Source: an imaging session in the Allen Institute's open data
# Nine in ten inhibitory cells of visual cortex stir with half a millimetre of movement

The mouse in this session hardly went anywhere. It watched films for 76 minutes and advanced its running wheel by about four metres. Yet the inhibitory neurons of its primary visual cortex registered even its twitches. Averaged over many half-millimetre shifts of the wheel, nine in ten of them became more active, with a peak more than half the size of that during several seconds of shuffling.

Against this near unanimity, two exceptions stand out. Two unusually large cells tended to dip when the rest surged. And a group of small cells near the surface, which had been fading since the session began, jumped back when a looped film gave way to other clips.

## The circuit and the experiment

Inhibitory interneurons are a minority of cortical neurons, and other work has divided them into families. Parvalbumin cells inhibit the cell bodies of excitatory neurons, and somatostatin cells inhibit their dendrites. VIP cells mainly inhibit other interneurons. Lamp5 cells supply slow inhibition in and near layer 1. The rare Sncg family includes large basket cells that contain the peptide CCK. Visual input and the animal's state of arousal reach these families in different proportions (Bugeon et al., 2022, Nature).

In this head-fixed, five-month-old male, the calcium indicator jGCaMP8s was targeted to inhibitory neurons of all families, with no marker to tell them apart. A two-photon microscope at the Allen Institute imaged 574 cell bodies about 11 times a second, in eight planes 40 to 324 µm deep. The planes span layer 1 and layer 2/3 of a column 400 µm wide. Activity is given mostly as ΔF/F, the change in fluorescence as a percentage of baseline.

This was a passive stage of a learning study, with no task. The mouse saw 28 different clips over 26 minutes, then one 81-second film looped 20 times, then 27 more clips. It moved appreciably for 7% of the time and never ran steadily. Film times here are two seconds later than logged, as both the display's frame count and the neurons' responses require. The pictures themselves and the pupil were not available, and whether the mouse had seen these films before is unknown.

## Almost every cell sees the film, and depth shapes what it reports

**1. Hardly any interneuron ignores the film.** Of the 574 cells, 573 repeated their response from one showing to the next better than chance. The median correlation between two single showings was 0.30, where chance reached about 0.03. It was 0.34 with the mouse at rest, and stayed at 0.30 after removing the signal of the neuropil, the mesh of fibres around each cell. Together the cells identified the moment of a held-out showing to within 0.3 s on 75% of attempts, against 1% by chance.

The 44 least reliable cells (correlation below 0.1) had about a quarter of the usual brightness, and 42 of them still responded to movement. They look poorly seen more than silent. Suppression by the film was rare too. At both ends of the session, 502 cells were more active during film than during the few seconds without it, and only 10 were less active. Such broad responsiveness is expected if each interneuron pools many differently tuned excitatory neighbours, so that almost any scene drives some of its inputs.

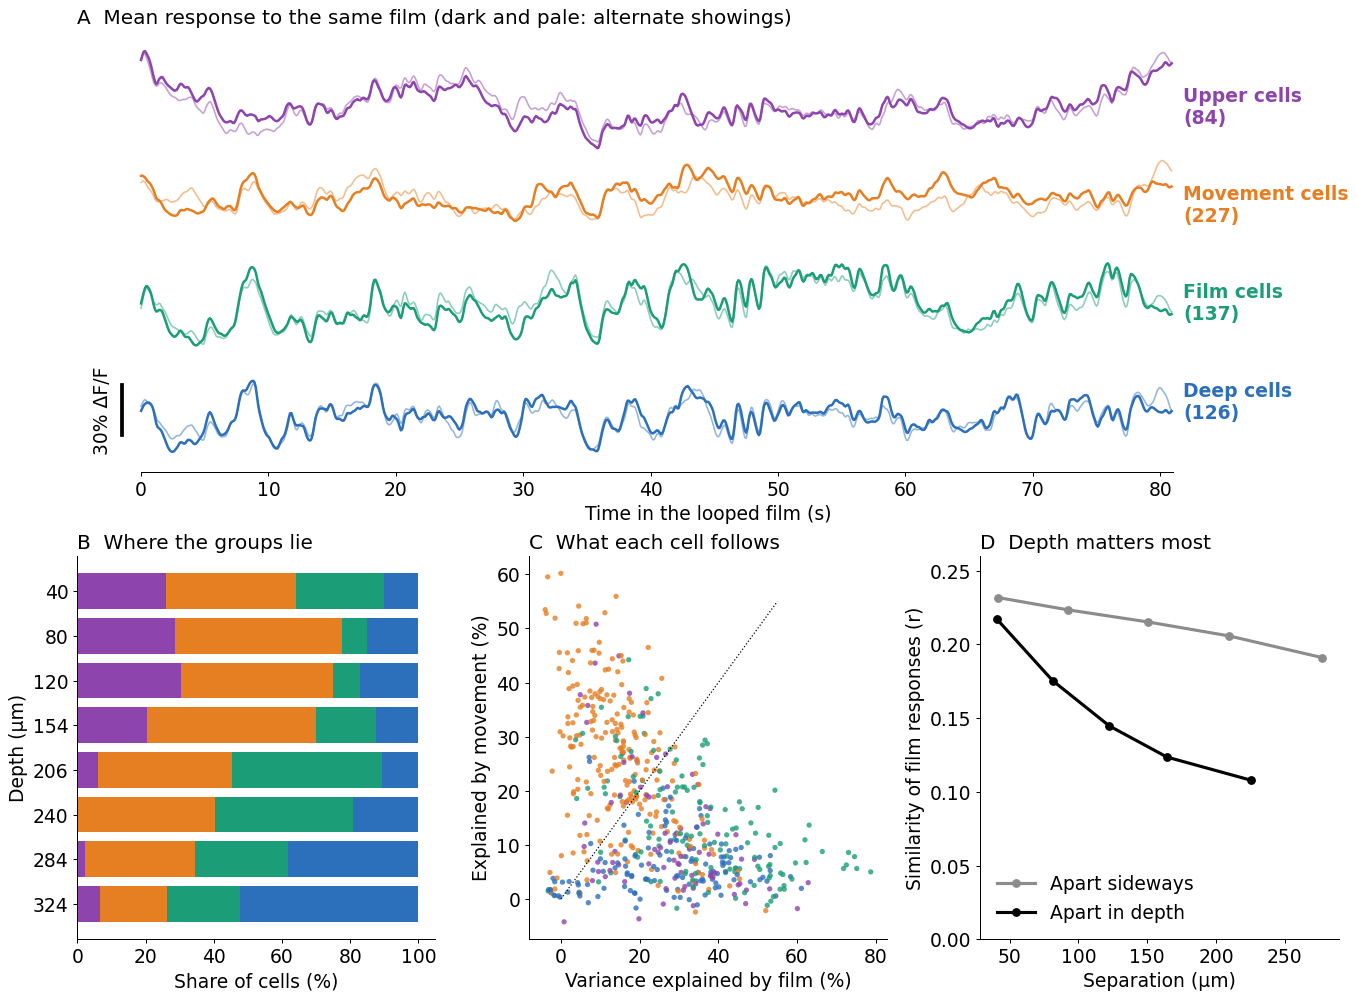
**2. Four overlapping groups weigh film and movement differently.** Cells that fluctuated together during the opening clips formed four broad groups (panels A to C). When they were grouped afresh during the closing clips, 84% kept their company, against 28% by chance. The groups shade into one another, so four is a convenient number and their names are only descriptions. The table gives the share of a typical cell's variance that the film, or wheel movement, predicted on held-out showings of the loop.

| Group | Cells | Location | Film | Movement |
|---|---|---|---|---|
| Upper cells | 84 | 88% at 154 µm or above | 27% | 8% |
| Movement cells | 227 | all depths, fewer at the bottom | 14% | 25% |
| Film cells | 137 | 72% at 206 µm or below | 34% | 11% |
| Deep cells | 126 | 63% at 240 µm or below | 28% | 5% |

Upper cells were the smallest, at 12.6 µm across, and film cells the largest, at 14.4 µm. Upper cells also drew something different from the film. Their average response rose and fell in slow swells and correlated at only about 0.3 or less with those of the other groups, whereas film cells and deep cells correlated at 0.67. Around the ninth second, for instance, three groups surged and the upper cells stayed low.

A reasonable guess is that movement cells and upper cells are rich in VIP and Lamp5 neurons, film cells in somatostatin neurons, and deep cells in parvalbumin neurons. The match cannot be exact. Thirteen film cells lay at 40 µm, where somatostatin cell bodies are scarce. Deep cells were also the faintest against their background, so their signal is the most likely to include neuropil.

**3. Cells differ more down the column than across it.** Neighbours within 100 µm of one another had film responses that correlated at 0.23 (panel D). About 230 µm sideways, the figure was still 0.20. At a similar separation in depth it had halved, to 0.11. Poorer imaging at depth and the changing mix of groups do not fully explain this. Among reliable cells of the same group, with noise allowed for, similarity still fell by about 40% in depth and only 10% sideways.

The fluctuations left over after subtracting the film response were more widely shared. They correlated positively in about 95% of all pairs, at 0.32 for neighbours, 0.31 sideways and 0.24 in depth. The likely arrangement is a state signal that bathes the whole column, laid over visual inputs that differ by layer. Cells across so narrow a field view overlapping parts of the screen, while ascending input and feedback from other areas end at different depths.

## A nearly still mouse is not a still cortex

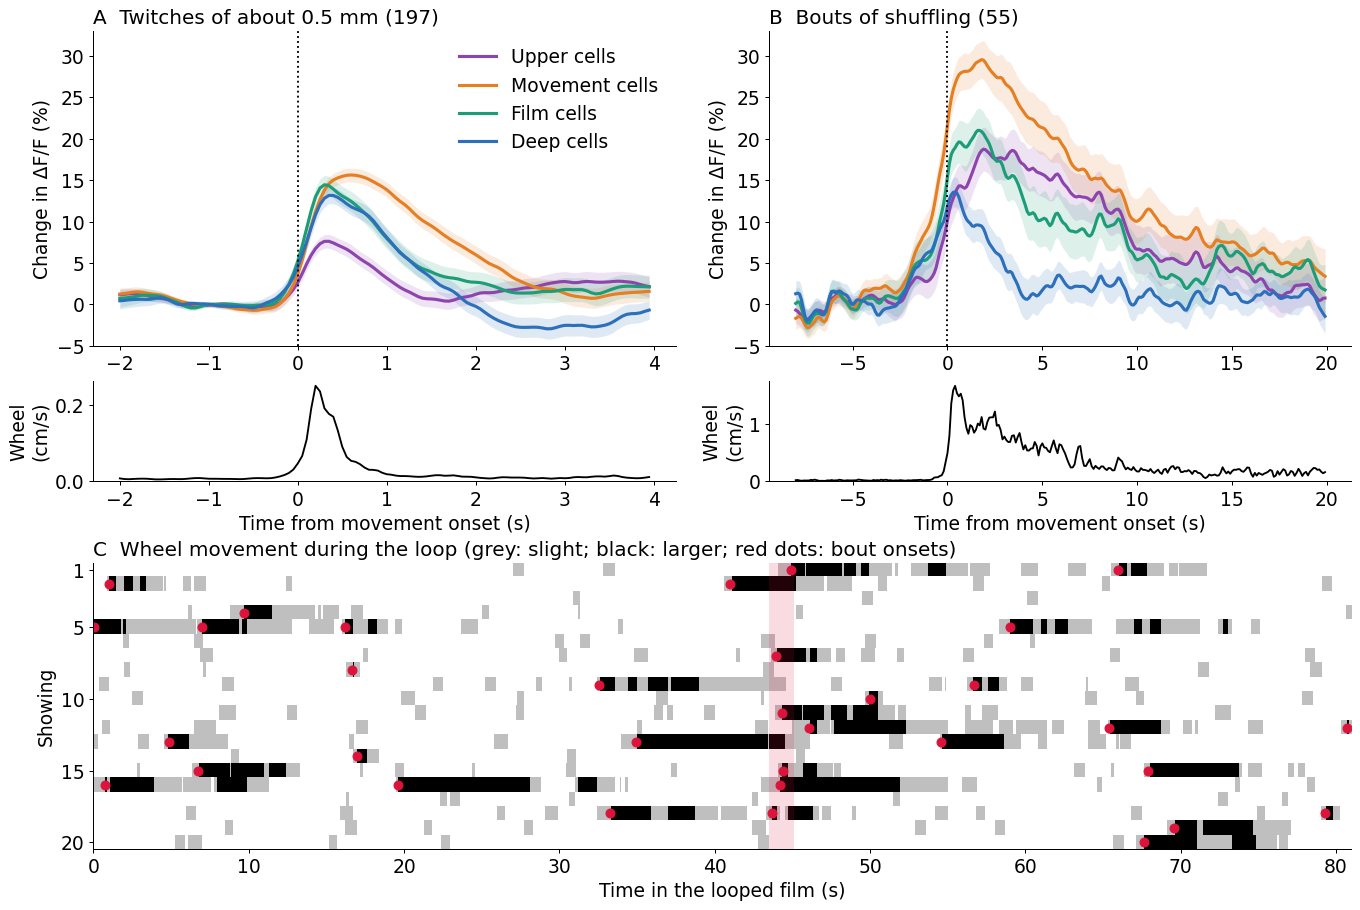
**4. On average, 90% of the cells rise with a twitch.** On 197 occasions the resting mouse jogged the wheel, by a median of about 0.5 mm, and settled again. Across these twitches, activity rose significantly in 519 cells and fell in four (panel A; shading is the standard error across events). The population rose along with the wheel and peaked at 13% ΔF/F after 0.4 s. It fell to half by 1.3 s, whereas the wheel had done so by 0.5 s. The rise appeared on 88% of individual twitches and was similar in each third of the session. Any one twitch was less unanimous: typically 71% of cells rose, against 49% at a quiet moment.

The film was not responsible. During the loop, activity in the second after a twitch rose by 10%, while at the same moments of other showings it rose by 0.3%. A jolt of the brain is an unlikely cause, because it should carry some cells into focus and others out, and should end with the movement. The neuropil brightened too, by 12%, but is unlikely to be the main source, since 80% of the cells that were at least twice as bright as their surroundings responded.

The twitch is probably the visible part of a brief arousal. In other mice, similar whole-body twitches accompany whisking and precede a widening of the pupil (Zimmer-Harwood et al., 2026, Journal of Neuroscience). Cortical axons that release acetylcholine and noradrenaline become active with even brief facial twitches (Collins et al., 2023, eLife). Those transmitters could excite some interneurons directly and reach others through the local excitatory network. Neither was measured here. What the session does show is that time ordinarily scored as stationary contains many population-wide events.

**5. Longer movements separate the groups and mostly add to the visual response.** Fifty-five well-separated bouts of shuffling each lasted about four seconds and covered about 4 cm. They excited 466 cells and suppressed two (panel B). Although the wheel travelled over sixty times farther than in a twitch, the population peak grew only from 13% to 22%. Activity began to climb a second or two before a bout, but this need not be anticipation. Slighter stirring preceded about 60% of bouts, and in the loop the same scenes raised activity almost as much on showings when no bout followed.

Deep cells barely distinguished the two kinds of event. They peaked at 13% for a twitch and 14% for a bout, and had fallen to half by 2.4 s after a bout began. The neuropil followed the same course, but so did the deep cells that stood out most clearly from it. Movement cells nearly doubled their response, from 16% to 30%, and took 6 to 8 s to fall to half. Upper cells took 9 s. So deep cells mark the start of an active spell, while movement cells and upper cells stay engaged through it and beyond. A fast excitatory volley followed by slower neuromodulation of particular families would produce this pattern, although cells may also differ in how fast they clear calcium.

During bouts, the typical cell's film response rode on a higher baseline but changed little in size, with a gain of 1.04 relative to rest (95% interval 0.95 to 1.14). Film cells were the most clearly amplified, by 1.23 (1.14 to 1.34). If they are rich in somatostatin cells, this fits reports that locomotion enhances that family's responses to large stimuli (Dipoppa et al., 2018, Neuron). The scarcity of suppressed cells argues against the simplest account of movement, in which VIP cells switch somatostatin cells off, at least while a film is playing. Others have likewise found that VIP, somatostatin and parvalbumin cells all become more active when mice move during visual stimulation (Pakan et al., 2016, eLife).

**6. One moment in the film may set the mouse moving.** Of the 33 bouts that began during the loop, six started between 43.7 and 44.9 s into the film, where about 0.5 would be expected (panel C). They occurred from the first showing to the eighteenth, so the tendency did not quickly wear off. Allowing for any position and several widths of window, so marked a cluster arose in about 2% of shuffles. The evidence rests on few events, however, and was not significant under some stricter definitions of a bout.

The interneurons surged two to three seconds earlier, even on the 11 showings when no bout followed. On those showings film cells climbed from 4% to 35% ΔF/F. A salient scene may drive the cortex every time and tip the animal into motion only sometimes. Nothing here shows that these cells cause the movement, and similar surges near 8 and 37 s brought no cluster of bouts. The result does suggest that some of a repeatable "visual" response may be repeatable arousal.

## Two large cells run against the crowd

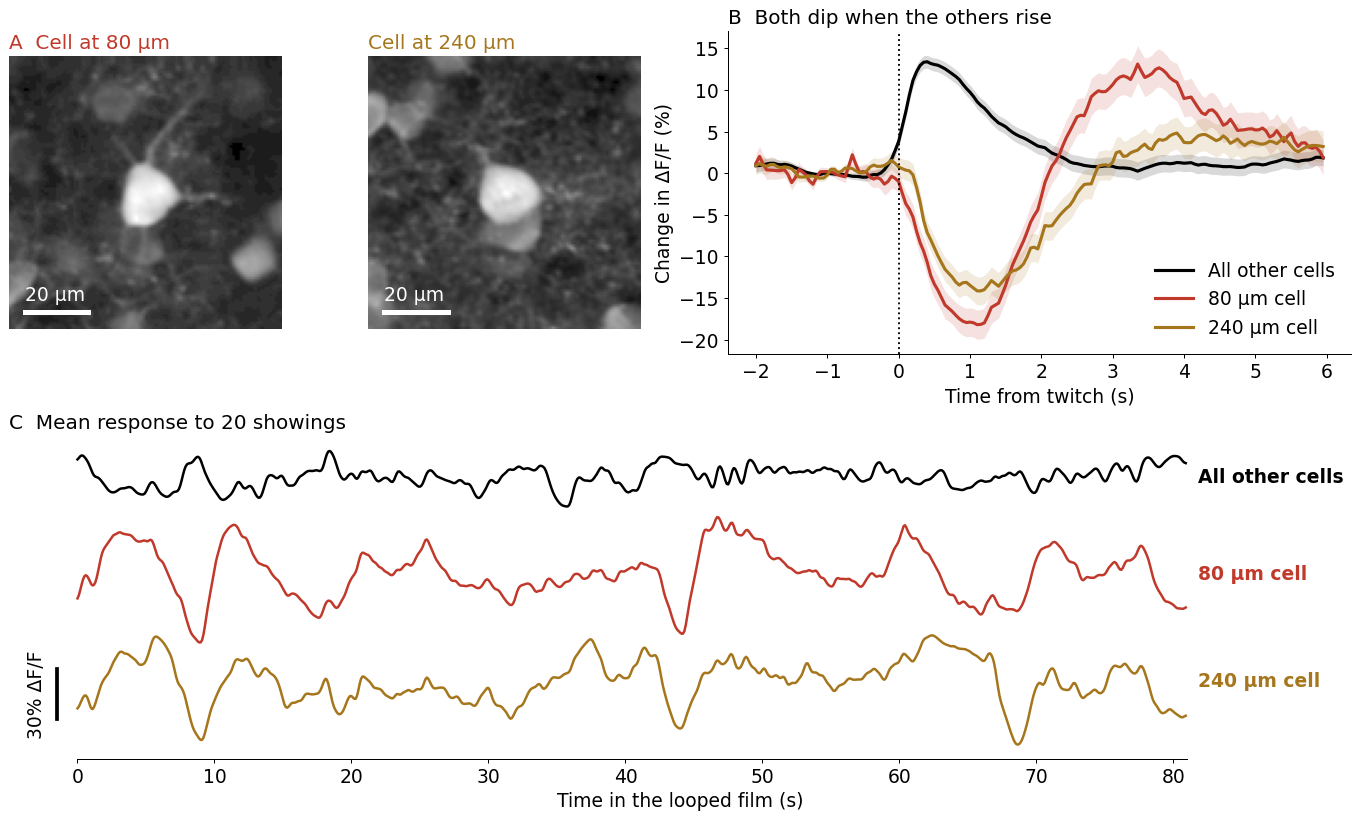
**7. The two most contrary cells are among the three largest.** One lay at 80 µm and the other at 240 µm. Each was nearly 20 µm across, against a median of 13.6 µm, and so had twice the usual cross-section. Their fast fluctuations were the most opposed to the population's, with correlations of −0.32 and −0.15. Each was the other's closest partner among all the cells, at 0.52.

After a twitch they fell on average by 18% and 14% ΔF/F, reaching bottom at about 1.1 s. They then overshot, by 13% and 5%, at three to four seconds (panel B). They did not need movement to do this. During 321 population surges with the wheel at rest, they fell by 18% and 10%. The film evoked deep troughs in both, near 9 and 44 s, just after the other cells rose (panel C). To dip so far, these cells must be substantially active the rest of the time.

Sustained movement did not hold them down. Both dipped as a bout began, but then climbed while the mouse was still moving. From three seconds into the 29 bouts that lasted over five seconds, they stood 34% and 11% ΔF/F above their earlier level. They oppose the onset of a surge more than movement itself.

The dips were present in their raw fluorescence while the surrounding neuropil brightened, so they are not a product of background subtraction. The two cells lay almost one above the other, but they were 160 µm apart, differed in outline and were scanned at different instants. They are not one cell seen twice.

Their behaviour recalls the Sncg family, whose members in visual cortex are almost all suppressed by gratings, yet are more active during running (Bugeon et al., 2022). In the hippocampus, CCK basket cells are suppressed when the surrounding network is active (Dudok et al., 2021, Neuron), although there the suppression extends through locomotion. My guess is that these are two such basket cells, inhibited by other interneurons and rebounding on release. If so, they would supply inhibition in the wake of each surge.

Several facts limit that guess. The very largest cell behaved like the majority, and two smaller superficial cells also dipped after twitches. Both large cells dropped when the films first began, but neither rose when they ended.

## Upper cells step up when the loop ends

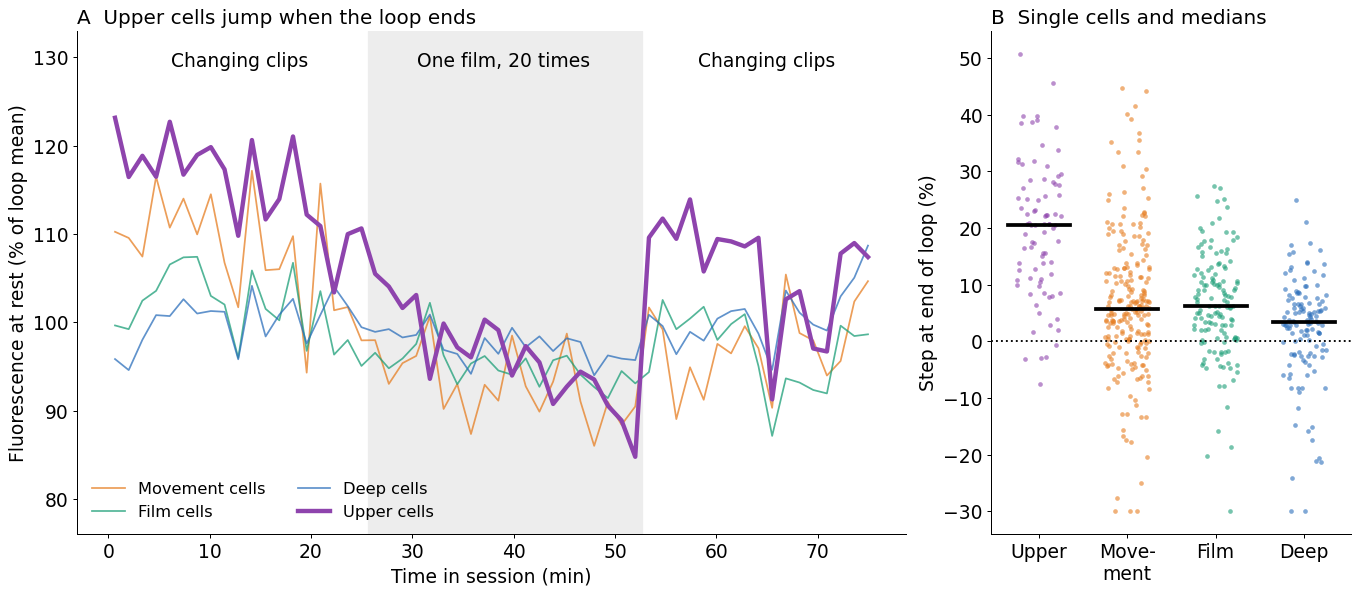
**8. Upper cells rise abruptly when the footage changes.** When the twentieth showing gave way to different clips, the fluorescence of the typical upper cell stepped up by 21% of its mean during the loop. This compares about seven minutes on either side, with the mouse at rest. Ninety-four percent of upper cells rose, whereas the other groups gained only 3% to 6% (panel B, with six low outliers drawn at −30%). Across all cells, the step shrank from 15% at 40 µm to 2% in the two deepest planes. Membership of the upper group was fixed from the opening clips, so these cells were not chosen for their step.

The step was twice the largest change at any other time, a 10% fall around the start of the loop. It also lasted. Upper cells stayed above their late-loop level in 25 of the 26 later clips with enough rest to measure. Their surrounding neuropil rose by only 4%, and other groups at the same depths by 7% to 11%. The focal plane crept by at most 6 µm over the session, which is a poor explanation for an abrupt change in one intermingled group. A bout did occur 13 s before the switch, but no bout far from the switch left a lasting rise. The mouse also moved less afterwards, for 1.5% of the time against 9% before.

It is tempting to read this as habituation followed by a response to novelty. VIP cells in this area are known to be driven by novel images and suppressed by familiar ones, after days of training (Garrett et al., 2020, eLife). Upper cells did decline across the loop, by about 16%, more than any other group. They may be showing a version of that effect within half an hour, perhaps through feedback arriving in layer 1.

Against this reading, upper cells also declined by 12% and 10% during the two blocks of changing clips. Much of the fading may therefore be bleaching, focal drift or slow adaptation unrelated to repetition. The loop also ended only once, and the later clips may simply have suited these cells better, for within the looped film they swung by about 25% from scene to scene. The selective jump is well measured, but novelty as its cause is a hypothesis.

## What this column suggests

In this one mouse, inhibitory activity in the upper layers of visual cortex had a common component and a layered one. The common component rose with the slightest stir of the body and reached nearly every cell. The layered component showed in which parts of a film a cell reported, how long it stayed active after movement, and how far it rose when the footage changed. Excitatory cells were not recorded, so the net effect on the cortex's output is unknown, particularly as some of these interneurons inhibit each other. Molecular identification of the same cells would test the two sharpest predictions: that the large contrary cells belong to the Sncg family, and that the upper cells are mostly VIP or Lamp5 neurons.

